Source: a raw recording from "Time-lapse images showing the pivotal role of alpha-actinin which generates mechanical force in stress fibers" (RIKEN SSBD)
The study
The authors compare mouse C2C12 myoblasts expressing an shRNA against all four isoforms of the actin crosslinker alpha-actinin with cells expressing a non-targeting shRNA. They use confocal time-lapse and FRAP of stress fibers, and phase-contrast migration movies on fibronectin-coated glass or 2.3 kPa polyacrylamide gel.

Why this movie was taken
It is one of several recordings in a single-cell migration assay, collected so that knockdown and control cells can be compared on stiff and soft surfaces. This one shows knockdown (not knockout) cells on glass, seeded sparsely and grown overnight. Grey is phase contrast, with no fluorescence (Nikon BioStation IM, 37 C, 5% CO2). Single panel, 353 x 265 µm, 0.441 µm per pixel; 25 frames, 10 min apart, 0 to 240 min. No stimulus or drug is recorded. Seven focal planes 2 µm apart were taken; the sharpest overall is shown throughout, so material at other heights may blur. Contrast is fixed and bright halos can clip; drift is not corrected. Stationary blurred rings or shading, and whole-field brightness changes, are probably instrumental (inferred).

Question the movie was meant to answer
How do sparse alpha-actinin knockdown cells on glass move and change shape over 4 hours?

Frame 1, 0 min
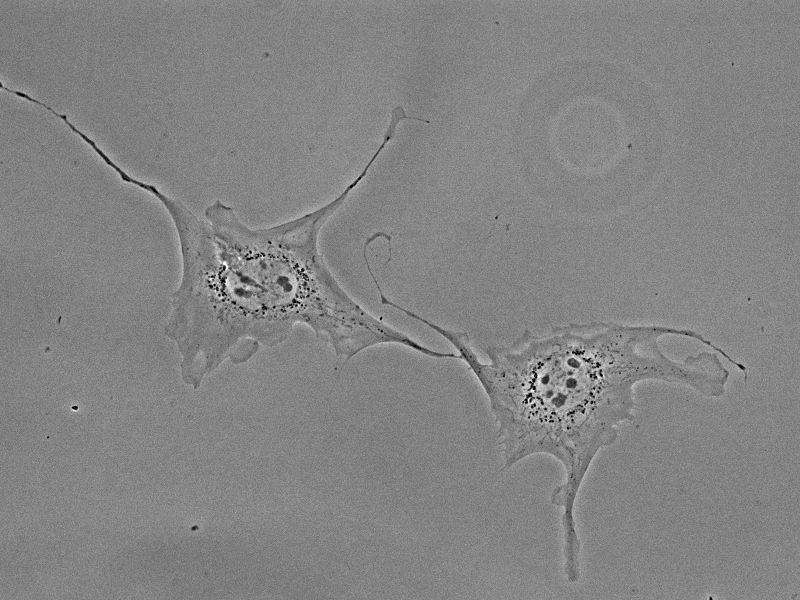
Two knockdown myoblasts are spread on stiff fibronectin-coated glass, each pulled in several directions at once with no single dominant front. Crawling normally couples actin polymerization, which pushes out flat lamellipodia, to integrin adhesions that grip the fibronectin, and to myosin II, which contracts stress fibers and retracts the rear. Alpha-actinin crosslinks actin filaments in those fibers and helps link them to adhesions, so depleting it tests whether cells can still coordinate protrusion, grip and release. Phase contrast shows only the resulting shape, not the fibers or adhesions.

Both cells have long, thin processes, one running over 80 µm from the first cell and out of view. These could be tails that failed to detach or extensions still growing; one frame cannot tell. Smoothly concave edges between anchored corners suggest that the cortex still bears tension, while small, thin lobes along the margins and at some process tips are probably lamellipodia. One process from each cell meets or crosses near the second cell, so contact may influence their movement. Each cell has one nucleus with prominent nucleoli, ringed by dark granules (probably lysosomes or lipid droplets), and looks flat and viable, with no sign of mitotic rounding or fusion. Direction and speed remain unknown.

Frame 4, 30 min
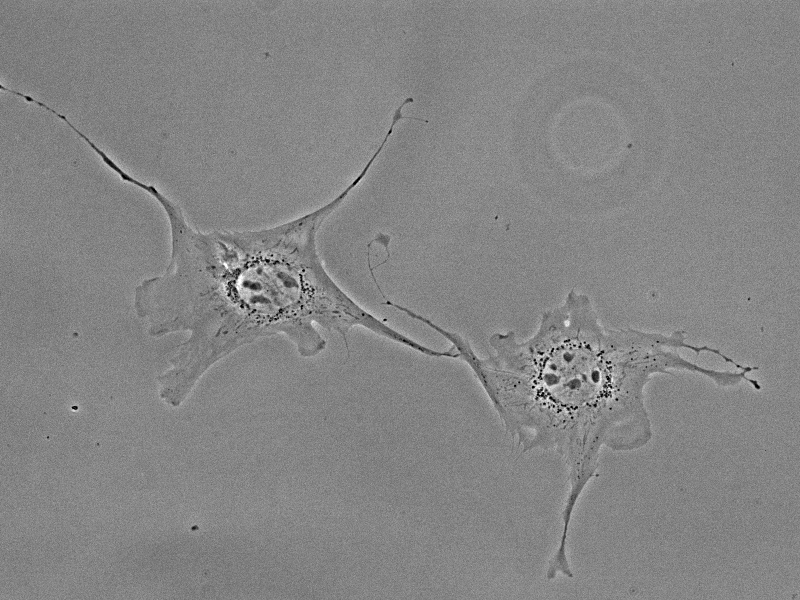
Both cells are protruding actively without yet moving their bodies: lamellipodia change over minutes while the long processes hold. The first cell concentrates its outgrowth on the side away from its neighbour, where two broad lobes advance about 15 µm, while its upper lobe withdraws within 10 min and a new one emerges below the nucleus. Its nucleus shifts only about 4 µm, and not toward those lobes.

The second cell pushes out new lobes above and below right of its nucleus, while its rightward arm thins to narrow, beaded strands. Its downward process thins, draws back slightly and then rebuilds a small forked tip, so thinning need not mean detachment.

Actin polymerization therefore works well enough to drive protrusion despite the knockdown. Opposing, still-attached processes probably keep either cell from committing to one front. The long process leaving view neither lengthens nor releases visibly, favouring a stable tether. Nucleoli also change arrangement in both cells, perhaps from nuclear rotation. Without control cells, none of this can be assigned to alpha-actinin loss.

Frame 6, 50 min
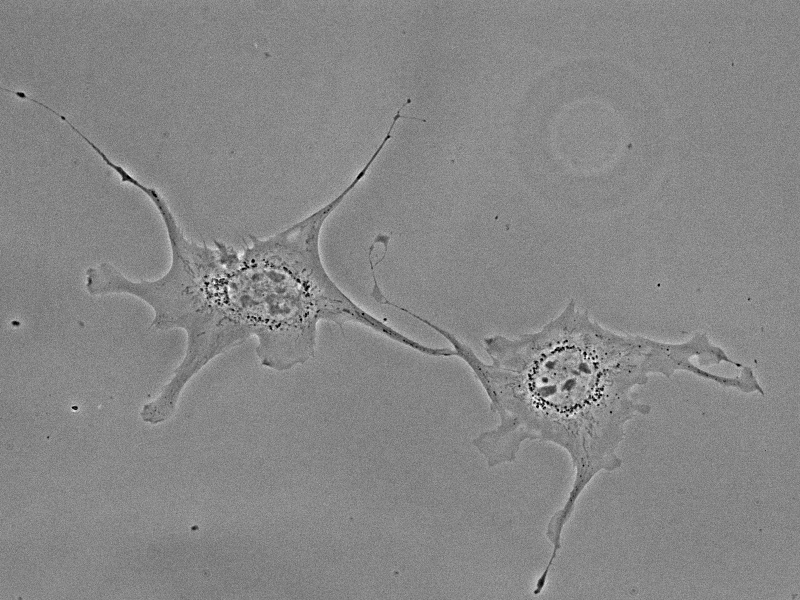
Both myoblasts keep turning over protrusions without leaving their places, and the first cell converts its broad front into separate arms. Its two outer lobes extend about 20 and 10 µm in 20 min, while the lobe between them forms a stub and is pulled back. The smooth, concave margins left behind suggest continued contraction between adhered tips. Below the nucleus, the lamella widens.

The second cell refills its once-beaded rightward arm with flat lamella and spreads a lobe at lower left as the lower-right one withdraws. Its downward process reaches about 13 µm farther but ends in a thread, so it is still not released. Its nucleoli turn together by roughly 30° around a nearly stationary center, supporting nuclear rotation, probably through cytoskeletal forces.

The first cell's nucleus looks larger and elongated, with paler, less distinct nucleoli. Flattening, focus or early prophase could explain this; the cell shows no mitotic rounding.

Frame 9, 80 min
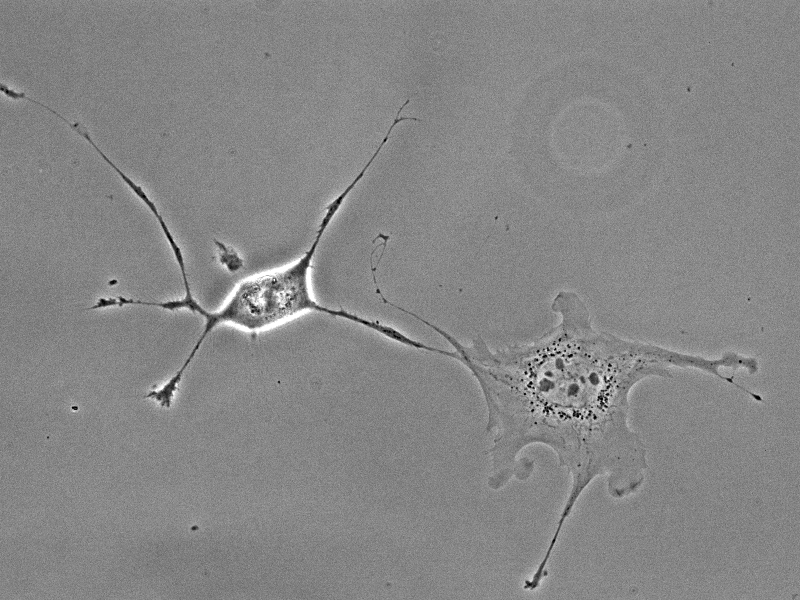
The first myoblast is in mitosis and already aligning its chromosomes. Its nucleoli and nuclear outline fade by 70 min, while the dark granules lose their neat ring and clump, consistent with chromosome condensation and nuclear envelope breakdown. Its lower lamella still extends until then; within the next 10 min the cell withdraws nearly all its flat lamella and draws into a thick, phase-bright body about 40 µm long. Inside it, a diffuse dark band lies between two clear zones, probably chromosomes gathering at the equator of a spindle (late prometaphase or metaphase). In other cells, CDK1-cyclin B1 disassembles adhesions at mitotic entry (PMC9106588) while RhoA and myosin II tighten the cortex, which would fit this speed. The early-prophase reading at 50 min thus gains support, and an apoptotic contraction looks unlikely; blebbing is not evident.

Rounding is incomplete: five thin processes still tether the body, showing that distal attachments outlast the lamella. The isolated scrap where its upper margin stood was visible beside the nucleus from the start, so it is probably material the cell sat on or carried, not a freshly torn piece.

The second cell stays flat, raising an upper lobe and reshaping its lower ones, so this collapse appears specific to the first cell.

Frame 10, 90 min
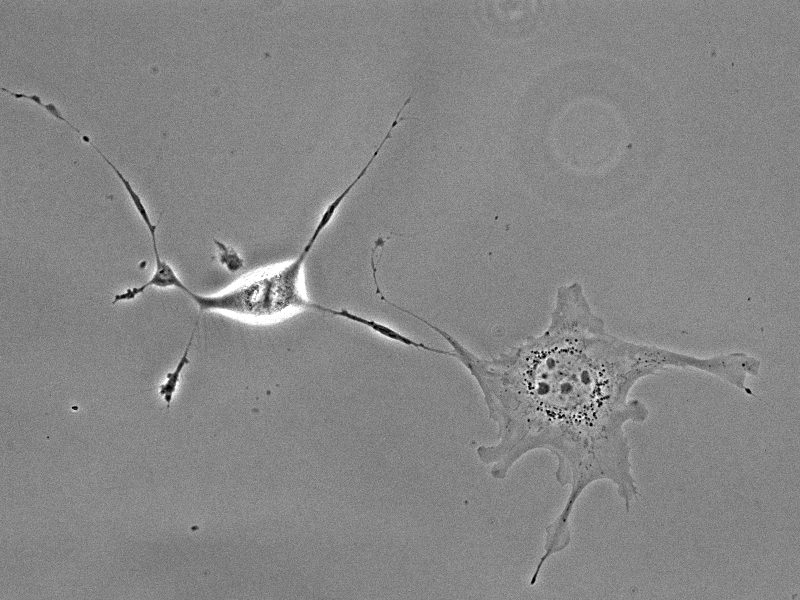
The first myoblast has reached metaphase or is very close to it. The chromosome band has sharpened into a dark bar about 12 µm long between two clear zones, as expected for chromosomes aligned edge-on within a spindle that excludes granules. This makes stress-induced or apoptotic contraction unlikely. The plate lies roughly across the cell's long axis, so division should run along that axis; in other cells, retraction fibers help orient the spindle this way.

The stronger halo indicates further thickening as rounding continues, but remaining tethers hold the body spindle-shaped. The lower-left process thins to barely visible fibers near the body, its tip shrinking into a beaded remnant. The left branch retracts about 10 µm, while its junction shifts toward the long upper-left process and swells with cytoplasm, probably because tension between the branches is unequal.

The second cell keeps reshaping small lobes, including one along its downward process, with no net migration.

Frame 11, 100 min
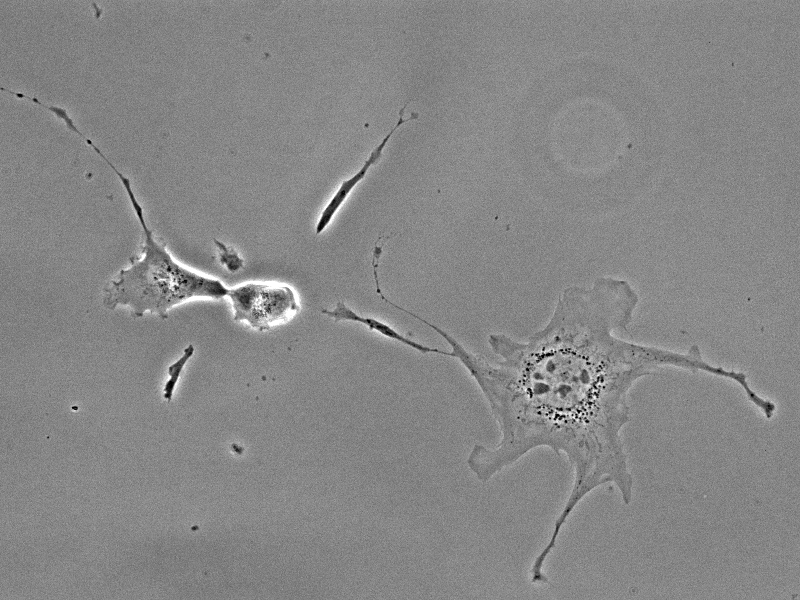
The first myoblast has passed through anaphase and furrowed almost completely within 10 min. Two daughters, each with its own granule cluster, now meet at a neck about 2-3 µm wide, confirming the mitotic reading and the predicted division along the tethered axis. An actomyosin ring, positioned by spindle signals, probably drove this constriction, so cytokinesis can proceed despite the knockdown; abscission cannot be judged. The neck lies roughly 18 µm to the left of the former plate, perhaps because unequal tethering shifted the dividing cell.

The left daughter, still joined to the long process, has already spread a broad, ragged-edged lamella over the former branch junction. The right daughter remains rounded, having lost both tethers. Three processes are now stranded as separate fragments, so they were torn or pinched off rather than reabsorbed. The one touching the second cell fans out at its severed end, suggesting actin assembly continues without a nucleus.

The second cell widens its upper lobes while its rightward arm thins and lengthens.

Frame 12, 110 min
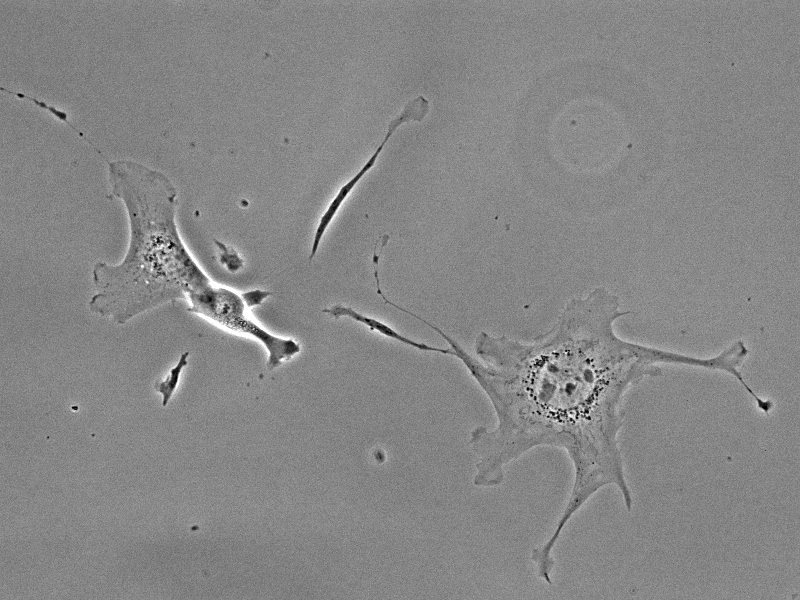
The daughters are leaving mitosis quickly, respreading and readhering to the glass. The left daughter sends a flat lobe about 30 µm along the long process, taking the thick base of that process into its lamella; beyond it only a thin, beaded strand remains. The old attachments probably served as a guide for Rac- and Arp2/3-driven spreading. The right daughter has elongated, grown an arm with a ruffled tip, and shows a rounded zone with dark spots, probably a re-forming nucleus with nucleoli.

Its body lies about 16 µm closer to its sister, and the narrow neck is hidden where they overlap or abut. A separate lower margin argues against furrow regression, but abscission remains unjudged.

The upper stranded fragment fans out at its far tip while its severed end tapers and extends, strengthening the case for actin assembly without a nucleus.

The second cell withdraws part of its upper lobe; its rightward arm forks, leaving its old tip on a thread. Its nucleus barely shifts.

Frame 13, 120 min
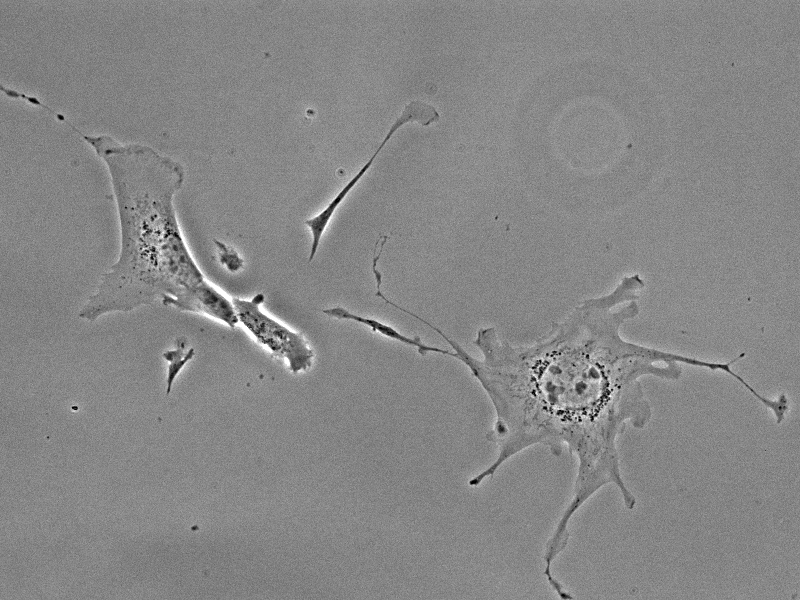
The right daughter is stretching out from its sister and is deeply constricted, its granules ahead of the pinch and its probable nucleus behind it. A waist about 2-3 µm wide separates the granule-filled front from a tapered lobe that holds several dark spots, probably nucleoli. This lobe lies where the daughter's rounded zone was at 110 min, has its own lower margin and overlaps the left daughter. The waist is therefore more likely a constriction within the right daughter than the division furrow, which is hidden under the overlap; abscission cannot be judged. The ruffled front advances about 8 µm as the granules shift the same way, suggesting that new traction is drawing the cell out while its nucleus lags.

The left daughter shows a pale oval with several dark spots, probably a re-formed nucleus with nucleoli, and fills its concave margin with lamella. The upper and lower stranded fragments reshape, the upper one gathering material into a three-cornered severed end; actin and probably myosin still work there without a nucleus.

The second cell extends its upper lobe about 15 µm but collapses the lower-left one to a stalk. Its rightward arm thins while the distal tip re-spreads. Its nucleus stays put.

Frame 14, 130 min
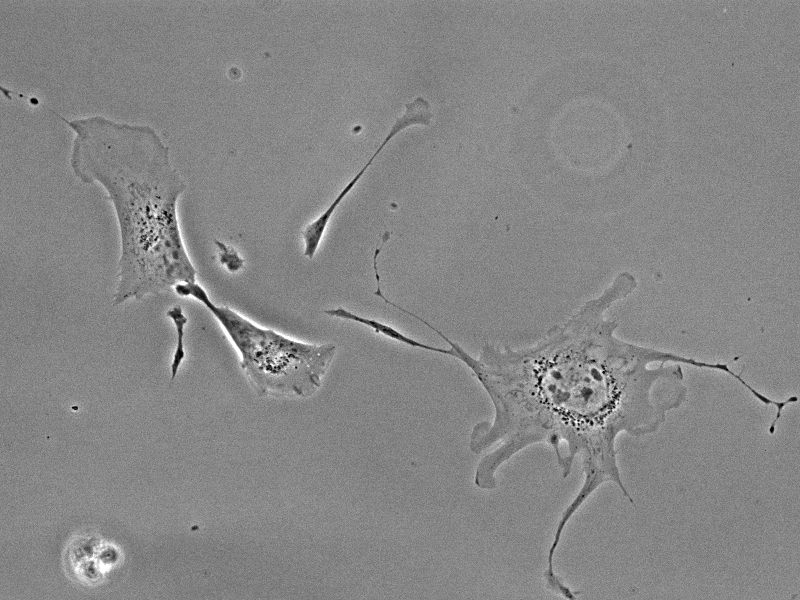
The daughters are polarizing away from each other, their first coordinated movement in opposite directions. The right daughter flattens from a rod into a fan-shaped lamella, with its front about 10-20 µm farther out and its granules shifted about 11 µm. Behind it, a phase-bright-edged tail narrows and ends in a knob against its sister. Arp2/3-driven spreading with new adhesions is probably hauling this trailing part out.

The tail runs smoothly into the fan, and the waist seen earlier has opened as dark spots, probably nucleoli, come to lie just behind the granules, so the nucleus seems to have been drawn forward through the constriction. The knob may be the division site, but abscission remains unresolved.

The left daughter enlarges its upper lamella by over 10 µm, retracts its lower-left corner about 16 µm, and shifts its granules upward.

The second cell re-spreads lower-left lobes and forks its rightward tip, again without travelling. A rounded, blurred cluster appears well away from the attached cells, probably a detached or dying cell drifting in.

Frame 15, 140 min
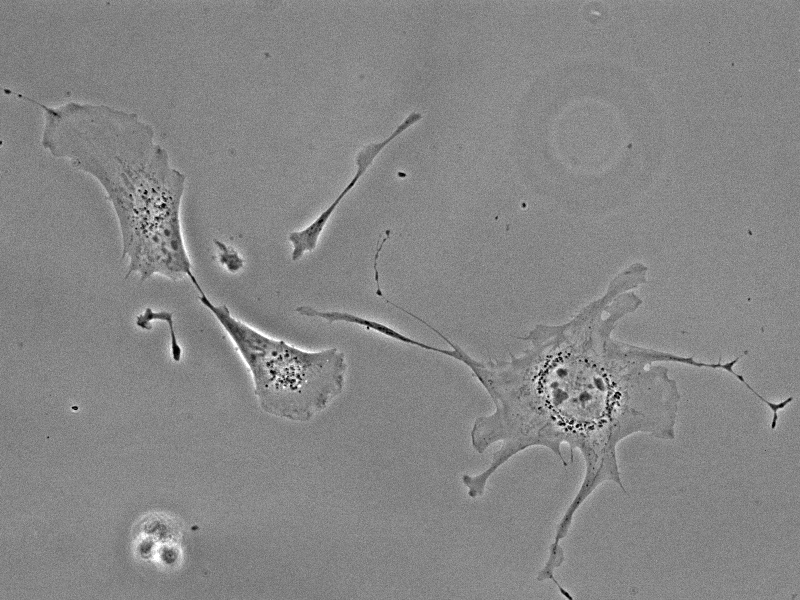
The daughters keep migrating apart, now as two polarized cells pulling on a shared strand. The left daughter advances its lamella about 13 µm along the old tether while its rear edge retracts about 10 µm, leaving short spikes that are probably retraction fibers. The right daughter widens its fan, pushing its lower margin out about 10 µm and moving its granules about 7 µm the same way. The knob between them is gone, replaced by a straight strand about 15 µm long and under 2 µm wide. This favours a stretched intercellular bridge, though a retraction fiber would look similar and the midbody cannot be identified.

The lower stranded fragment extends one end about 15 µm sideways as the other shortens and thickens, so protrusion and retraction can both occur without a nucleus. The fragment touching the second cell extends its free end about 13 µm.

The second cell extends and splits its upper lobe and refills lamella on the right, but its nucleus stays put. The rounded cluster drifts about 30 µm, confirming it is unattached.

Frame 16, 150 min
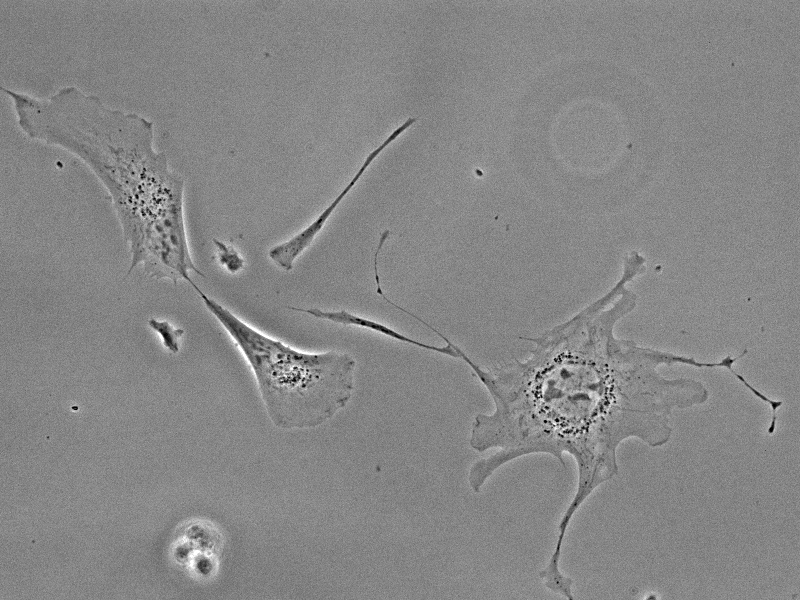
The daughters stay polarized in opposite directions, but the strand between them does not stretch. The left daughter's lamella advances another 13 µm or so along the old tether and its granules move about 6 µm the same way, while its spiked rear edge hardly retracts. It is therefore elongating; rear adhesions and perhaps the strand probably hold it back. The right daughter's fan gains only about 4 µm and its granules follow equally slowly. Its concave, phase-bright edges suggest tension along the tail. The strand remains about 13-15 µm long, so abscission is still undecided.

The upper stranded fragment advances its broad lower end about 10 µm while its far tip withdraws slightly, and the lower fragment pulls in its side arm and becomes compact. Contractility probably persists without a nucleus.

The second cell extends a right-hand lobe about 13 µm and re-fans its downward tip, while its upper lobes narrow and its distal right tip draws back. Its nucleoli rearrange, but its nucleus moves only about 3 µm.

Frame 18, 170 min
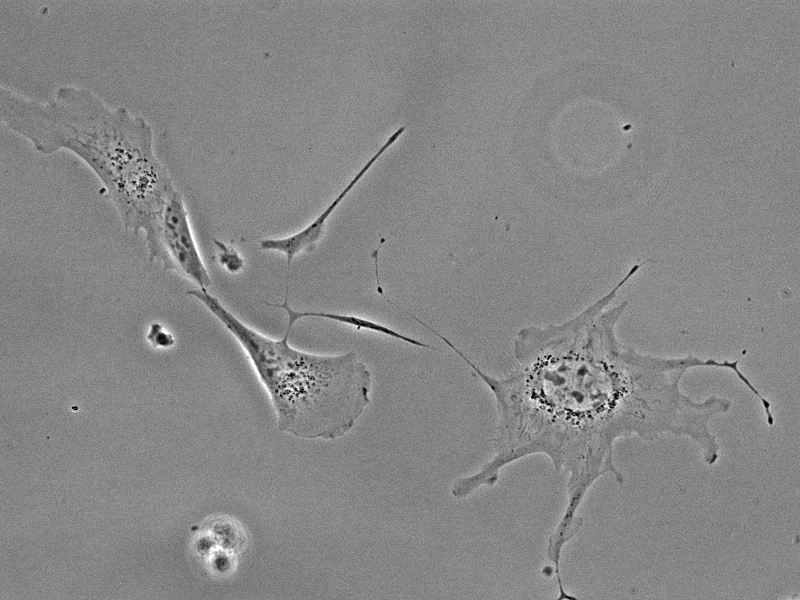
The daughters stay polarized, but the strand between them shortens instead of stretching. By 160 min it has shrunk from about 15 µm to a dark knob, and by 170 min the left daughter's rear and the right daughter's tail meet there, the tail tip growing past it. Both rears have extended toward the knob, a dense dot on the line joining the sisters. It could be a midbody on a remaining bridge, so abscission remains undecided.

The left daughter's front spreads along the old tether out of view. Its granules advance about 15 µm in 20 min while its probable nucleus stays behind, narrowing along the cell axis, perhaps under lateral squeezing. The right daughter's fan gains about 8 µm.

The right daughter also sprouts an arm that meets the fragment beside the second cell; a thread joins that fragment to the upper one. These look like adhesive contacts; fusion cannot be judged. The fragment's other end pulls away from the second cell. The lower fragment curls, then rounds up to about 11 µm, suggesting contraction and perhaps weaker adhesion.

The second cell remodels its lobes without moving its nucleus.

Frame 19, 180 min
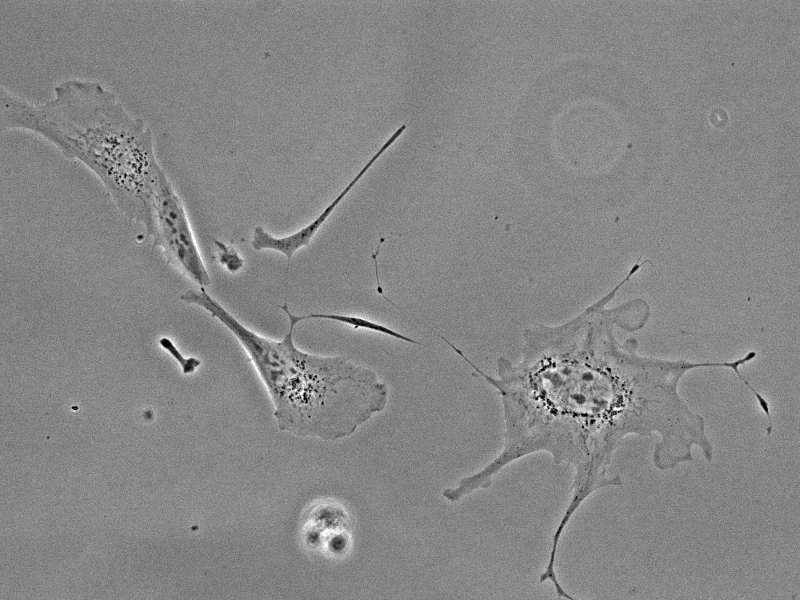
The daughters keep crawling apart while still meeting at the small dark knob, so each is stretching away from a common rear point. The right daughter's fan gains about 6-8 µm and its granules follow by about 3 µm, yet its tail tip stays by the knob and spreads a small lobe. The left daughter's granules advance about 5 µm, its rear tip holds, and the arm along the old tether narrows. The right daughter's nucleus is now easier to recognize by several probable nucleoli just behind the granules. Both nuclei therefore trail their granule clusters, perhaps because the centrosome and organelles sit ahead. Abscission remains undecided.

The right daughter thickens its arm onto the neighbouring fragment, whose free end draws back about 5 µm as its thread to the upper fragment fades, probably parting. The lower fragment is now a dumbbell about 20 µm long; it has either re-extended or tipped over.

The second cell loses part of its own reach: the long, fine thread to its left-hand tip parts, leaving two dark knobs and a stub on the glass, probably because tension outlasted the thinned shaft. It also swells an upper spike into a disc-shaped lobe and thins its downward process, without migrating.

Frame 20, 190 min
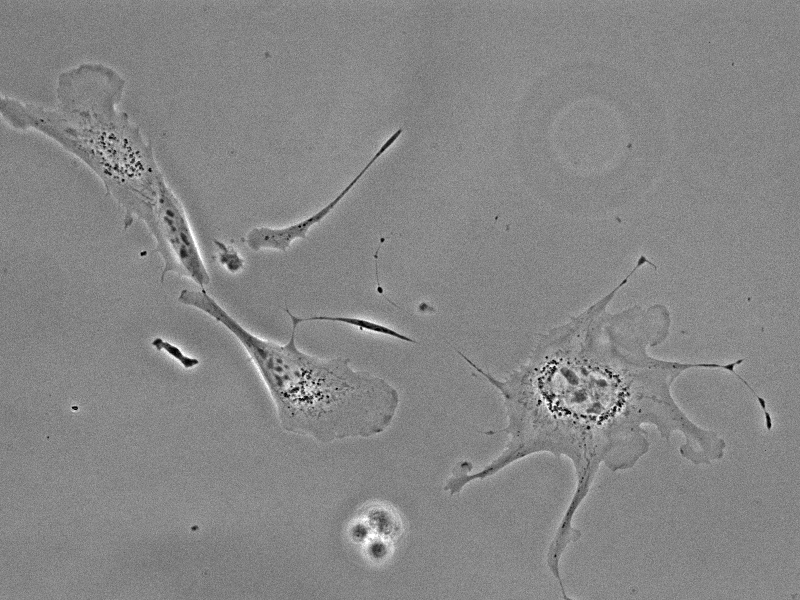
The left daughter is opening a second front while still stretched from its rear. A rounded, necked lobe of lamella extends about 9 µm from its upper side as its arm along the old tether narrows further, so the two fronts may be competing for Rac activity and actin. Its granules shift about 3 µm forward, but its nucleus and tapered rear stay put. The right daughter advances a smoother front about 5 µm, with granules barely following and its tail still at the knob, so abscission remains undecided.

The second cell reels in the freed end of its broken left-hand thread by about 12 µm, widening the gap to the neighbouring fragment, while the severed stub and knobs stay on the glass. The remaining shaft still held tension, so its recoil is slow rather than a snap, probably limited by adhesions along it. The cell merges its disc-shaped lobes into a broader lamella, raises another beside the downward process and refills that process, while its lower-left arm narrows to a stalk behind a splayed tip. Its nucleoli rearrange but the nucleus barely moves: protrusion without net travel persists.

